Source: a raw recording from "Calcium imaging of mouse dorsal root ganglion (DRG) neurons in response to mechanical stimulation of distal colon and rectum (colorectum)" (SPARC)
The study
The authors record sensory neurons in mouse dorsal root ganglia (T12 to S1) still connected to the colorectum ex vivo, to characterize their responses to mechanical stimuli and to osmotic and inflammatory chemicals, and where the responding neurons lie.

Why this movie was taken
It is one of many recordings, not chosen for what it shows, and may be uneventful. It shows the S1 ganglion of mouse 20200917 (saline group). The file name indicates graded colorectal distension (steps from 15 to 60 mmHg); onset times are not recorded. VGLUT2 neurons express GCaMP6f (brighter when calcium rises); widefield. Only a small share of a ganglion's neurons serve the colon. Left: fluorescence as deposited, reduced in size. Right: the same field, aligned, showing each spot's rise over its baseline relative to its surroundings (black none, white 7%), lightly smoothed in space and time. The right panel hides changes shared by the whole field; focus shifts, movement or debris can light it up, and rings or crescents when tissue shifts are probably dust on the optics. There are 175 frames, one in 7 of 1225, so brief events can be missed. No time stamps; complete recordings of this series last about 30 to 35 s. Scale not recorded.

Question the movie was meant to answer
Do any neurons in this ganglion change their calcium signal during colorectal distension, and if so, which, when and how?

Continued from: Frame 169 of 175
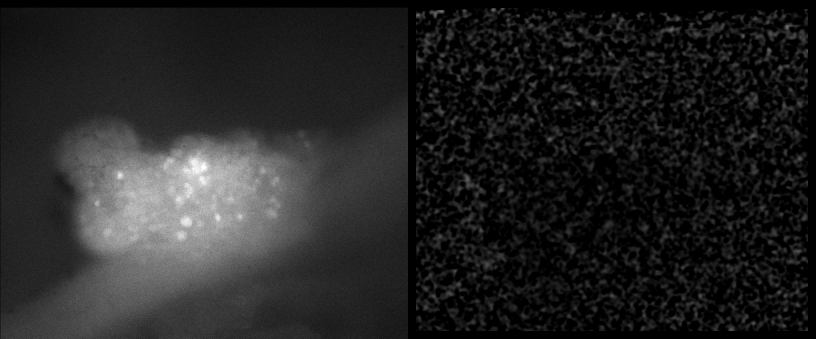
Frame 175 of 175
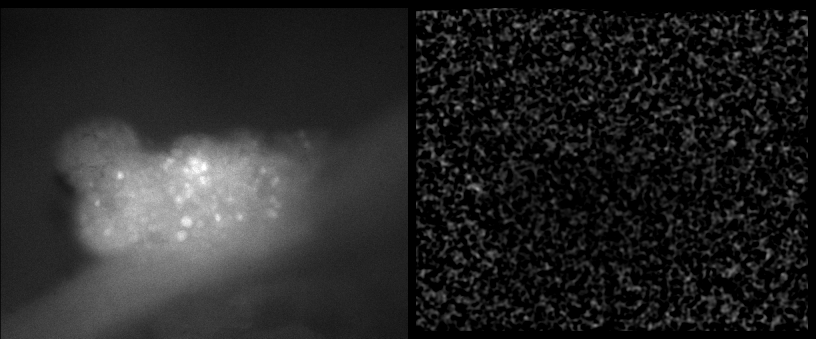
The ganglion's neurons end the recording near baseline. The small VGLUT2 soma below the bright upper group finishes clearing its calcium by about frame 172 and does not fire again in the time left. A faint fleck at the notch margin in frame 175 sits on an edge that lights up whenever the ganglion is near rest, and noise rises across the whole field there, probably because smoothing has fewer frames to average at the end.

Over the whole recording, the ganglion's position marks four probable pressure steps, and no clearly visible soma follows them as a mechanosensitive afferent should, rising with each step above its threshold. One soma does show credible calcium transients: a brief one late in the third step and a long one after the fourth was released. Its silence through the fourth step makes it look more like a spontaneously active or slowly after-discharging neuron than one that encodes pressure. Weak or deep responses remain possible, since S1 holds only a small share of colorectal afferents, 8.3% of those mapped in one study (PMC6513768), and some may lie on the unseen side.

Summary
The S1 ganglion holds sensory somata, a few of which serve the colorectum. From other work, gut stretch evokes spikes that travel to the soma and admit calcium, which GCaMP6f reports as a compact, cell-sized rise. Times assume the usual 30 to 35 s recording.

The ganglion is pulled abruptly from rest four times and held for about 24 frames (4 to 5 s) each time: near frames 8 to 31, 40 to 64, 73 to 96 and 105 to 129 (about 1.5 to 6, 7 to 12, 14 to 18 and 20 to 24 s). It rests for about 8 frames between holds and stays near rest after 130. These holds are probably the four pressure steps. They recur at the same frames in another recording of this ganglion and in an S1 ganglion of another mouse, and published practice is four valve-driven 5 s steps (PMC6513768).

Most visible VGLUT2 neurons stay near baseline throughout. One small soma below the bright upper group rises briefly near frames 87 to 95 and again, for longer, from about 134 to 168 (25 to 31 s).

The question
The movie answers the question in part. One neuron changes its calcium signal credibly. It brightens for about 2 s late in the third step (clearest at frames 92 and 93), stays at baseline through the fourth (frame 115), then brightens just after release, with peaks near 145 and 162 and a dip near 154. The tissue is nearly still during both events and neighbouring somata do not change, so movement or refocusing is unlikely. Because it does not fire at the strongest step, its link to distension is unproven.

No other clearly visible soma shows a convincing response to any step. Spots that held through the fourth step vanished together at frames 129 to 131 and are best explained by displacement and refocusing. Brief, weak or deep responses could be missed in the widefield haze, and the pressures themselves were not recorded.

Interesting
1. One small soma fires briefly late in the third step and for 6 to 7 s after the fourth is released. It could be an after-discharging colonic afferent, one excited by unloading, or a spontaneously active cell. I am fairly confident of the calcium rise, but not of its cause. Repeated staircases with logged pressure, a record without distension, and nerve block would separate these.

2. The ganglion itself moves with the stimulus, in square steps that are largest at the fourth. I am fairly confident that these are the pressure steps, passed on through the attached nerve. A logged valve signal would confirm it, and the movement could then date distension in recordings that lack onset times.

3. The largest pull brings small cells at the far end into focus and lowers the contrast of others, mimicking a plateau response. Confidence is high that these are not calcium signals, since all reverse together. A calcium-independent reference label or depth-resolved imaging would allow true sustained firing to be recognised.

